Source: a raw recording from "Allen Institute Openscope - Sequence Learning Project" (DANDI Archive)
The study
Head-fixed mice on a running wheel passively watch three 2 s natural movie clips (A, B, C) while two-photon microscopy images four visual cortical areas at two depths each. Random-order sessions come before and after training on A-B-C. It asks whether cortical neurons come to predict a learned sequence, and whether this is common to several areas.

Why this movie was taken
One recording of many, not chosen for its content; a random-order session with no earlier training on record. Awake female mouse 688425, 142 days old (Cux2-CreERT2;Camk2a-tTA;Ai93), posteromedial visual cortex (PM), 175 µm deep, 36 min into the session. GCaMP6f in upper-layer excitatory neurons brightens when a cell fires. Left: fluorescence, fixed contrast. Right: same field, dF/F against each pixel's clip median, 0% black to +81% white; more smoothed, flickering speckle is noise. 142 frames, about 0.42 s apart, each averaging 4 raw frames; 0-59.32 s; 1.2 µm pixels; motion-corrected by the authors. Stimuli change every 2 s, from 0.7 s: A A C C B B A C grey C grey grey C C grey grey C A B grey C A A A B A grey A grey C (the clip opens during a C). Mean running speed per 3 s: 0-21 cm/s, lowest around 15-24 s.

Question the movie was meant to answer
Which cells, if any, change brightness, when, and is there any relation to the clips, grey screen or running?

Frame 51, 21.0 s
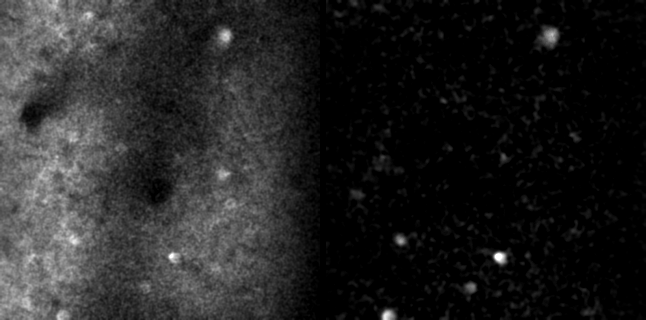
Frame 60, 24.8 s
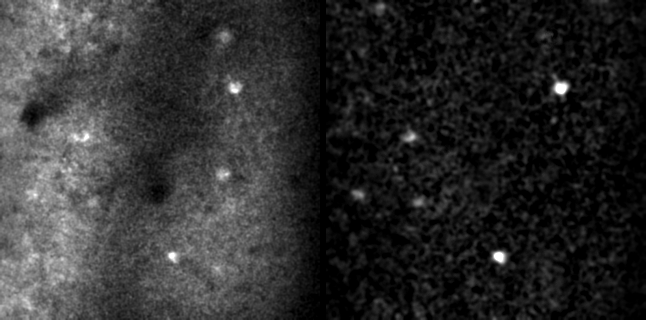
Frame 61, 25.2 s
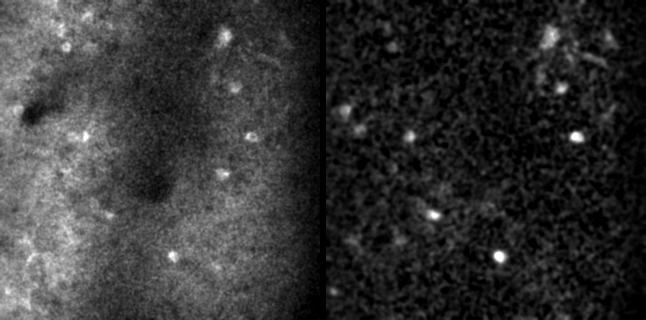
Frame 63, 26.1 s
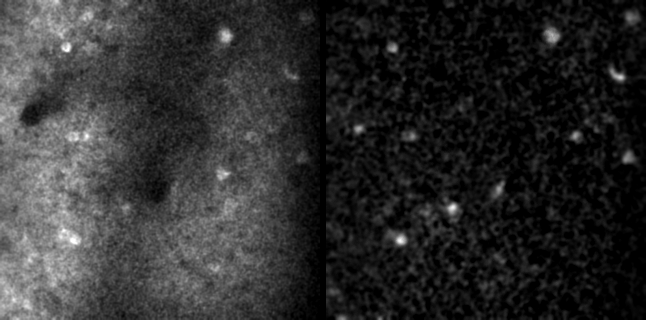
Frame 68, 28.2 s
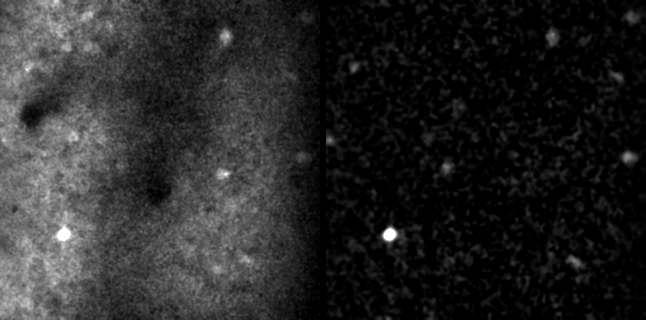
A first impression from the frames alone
Grey-preferring neuron fires late in grey and peaks again in back-to-back greys although nothing visible changes. Seen: this soma fires in seven of eight greys, usually more than 1 s in, and is otherwise lit only as a clip begins. In the grey pair from 20.7 s it appears at 22.3 s, nearly fades, and rises again at 24.4 s. The greys from 28.7 s also hold two peaks, and it is lit late in grey at 40.4, 54.7 and 58.5 s. Known: release from suppression or drive by a blank screen should follow clip offset, and two consecutive greys contain no physical transition. Inference: a second peak near the 2 s trial period could reflect timing or expectation of the next clip, beyond a plain grey or OFF response. Slow rebound, intrinsic bursting and chance remain possible, since there are only two double greys here.

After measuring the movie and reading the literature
A neuron that fires only during blank screens
In two one-minute excerpts four days apart, one neuron in a mouse visual area fired during 13 of 18 blank grey periods and in none of 40 movie clips, usually after a delay, but there is no consistent sign that it keeps time with the hidden 2-second trial boundaries.

The deciding tests for a timing signal, whole-session alignment to hidden boundaries and long grey blocks, cannot be run here, and what can be tested goes mostly against it. The preference for blank screen is another matter and is well supported for this one cell.

A neuron quiet during movies and active on grey could be released from suppression, driven by the blank itself, or counting time until the next clip. This soma crosses threshold in 7 of 8 greys and 0 of 21 clips. It was picked from about 94 cells, so that alone proves little. The same field was imaged four days later, after a training session, and registers well. The same cell, fixed beforehand, responds in 6 of 10 complete greys and 0 of 19 clips, with smaller peaks. Across 34 matched cells grey preference correlates between days (rho 0.51), so stability is a general property here. Motion, repeated frames and neuropil do not explain it.

Lateness is a tendency. Threshold is crossed 0.23-1.59 s into grey in the first movie, after 1 s in 3 of 5 runs, and 1.39-2.45 s in the second. Clips stop the cell within about a second. This resembles a slow, irregular build-up cut off by the next clip; whether clips actively suppress it is unseen.

The two-peak claim rests on one of four multi-grey runs. From 20.8 s the signal falls from 68 to 16% and returns to 99%. From 28.8 s there is only a shallow ripple at 1.07 and 2.33 s and then decline. Four days later a double grey gives a weak sustained response whose autocorrelation near 2.1 s is high (0.96) on very few points, and a triple grey gives maxima near 2.0, 3.3 and 4.5-5.4 s, with autocorrelation -0.51 at that lag. The one clear second bump comes as running resumes, neuropil peaks and active cells rise from 4 to 22. Yet the cell is silent at the four largest population peaks, and speed relates to its grey responses with opposite, non-significant signs in the two sessions, so arousal is possible for that bump but not shown.

The nearest paper opened, PMC13496207, describes layer 2/3 excitatory neurons in PM that are inhibited by stimuli and ramp up through grey in naive mice with random timing, and argues against prediction. What is left is one cell with natural movies, followed over days, with irregular single trials: 5 of 18 greys missed. No paper for this dandiset was found. The data are about a minute of each session at 0.42 s per frame.

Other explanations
(1) Expectation or timing of the next 2 s boundary. FOR: the 20.8 s pair peaks at 1.92 and 4.02 s; autocorrelation near 2.1 s is 0.67 there and 0.96 in the later 14.8 s pair, though on only 5 or so point pairs and, in the latter, on a weak sustained signal of 9-18%. AGAINST: the same lag gives -0.97 in the 28.8 s pair and -0.51 in the triple grey, the longest run; the triple has maxima at about 2.0, 3.3 and 4.5-5.4 s; in second and later greys the later session is nearly flat by phase. So 1 of 4 multi-grey runs shows clear peaks 2 s apart. About 0.04.
(2) Arousal or running causes the second bump at 24.4-24.8 s. FOR: speed goes from 1 to 10 cm/s across 24 s (record), neuropil rises to its clip maximum, +7.8% at 25.2 s, active cells go from 4 to 22. AGAINST: neuropil peaks 0.4 s after the soma; the four frames with most active cells (10.5, 12.6, 13.0, 38.7 s) find this cell silent, and speed against response amplitude is rho +0.58 in one session and -0.52 in the other, neither significant. About 0.3 for that bump only; not a cause of grey preference.
(3) Plain OFF or luminance response: FOR, onset at 0.23 s once. AGAINST, usual delay over 1 s and lasting firing. About 0.1.
(4) Eye position, pupil, or a receptive field seeing something only on grey: untested. About 0.1.
(5) Response to clip onset after grey: the 24.8 s rise starts before the boundary, and other grey-to-clip changes show only decay; 0.42 s frames limit this.
(6) Artefact or chance selection: controls and replication; <0.02.

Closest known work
Nearest, PMC13496207 (opened; introduction, class results, random-interval section and part of the discussion read; figures not seen). SAME: two-photon imaging in PM of passive mice, layer 2/3 excitatory neurons inhibited by stimuli ramp up in grey and are reset by the next stimulus, in naive mice with random timing, plateau after about 4 s; 17-43% of excitatory VIS neurons; prediction rejected. DIFFERS: 0.2 s audio-visual gratings, stationary mice, cluster averages. LEFT AS NEW: one cell with natural clips, seen twice four days apart, with irregular single-trial release.
PMC12094227 (opened, passages): visual areas ramp through omissions without a response locked to the omitted time; trained task, spikes.
PMC10849505 (opened, passages): V1 layer 2/3 with trained sequences has grey-responsive cells and timed activity in grey; 0.8 s greys, cells not tracked over days.
PMC5289925 (not opened, abstract only): contextual modulation of many single visual cortex neurons is stable over 14 days, so stability over days is not new in kind.

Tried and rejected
Could the data handling have produced it? Left-panel fluorescence was used, so the dF/F baseline and display do not matter; averaging 4 raw frames (0.42 s) blurs onset times but cannot create a 1.3 s trough; single plane, not a projection. The excerpts are about 1 min of each session, so rates may not represent the whole session. Neuropil weight and ROI size; motion, repeated frames, saturation. 2 s phase: second and later greys by 0.5 s bin 0.32, 0.21, 0.00, 0.10 here and 0.06, 0.14, 0.15, 0.12 later. Search for similar cells in 6 movies: most hits fire in one to three greys, and at p<=0.03 chance alone would give several hits in 392 cells. Cell (92,202) shares the 24.8 s peak and its matched position four days later is also grey-biased (0.83 and 0.79), but it is weak in the other greys here.
Tests that could not be run: whole-session alignment, long grey blocks, eye and pupil, running at finer than 3 s.

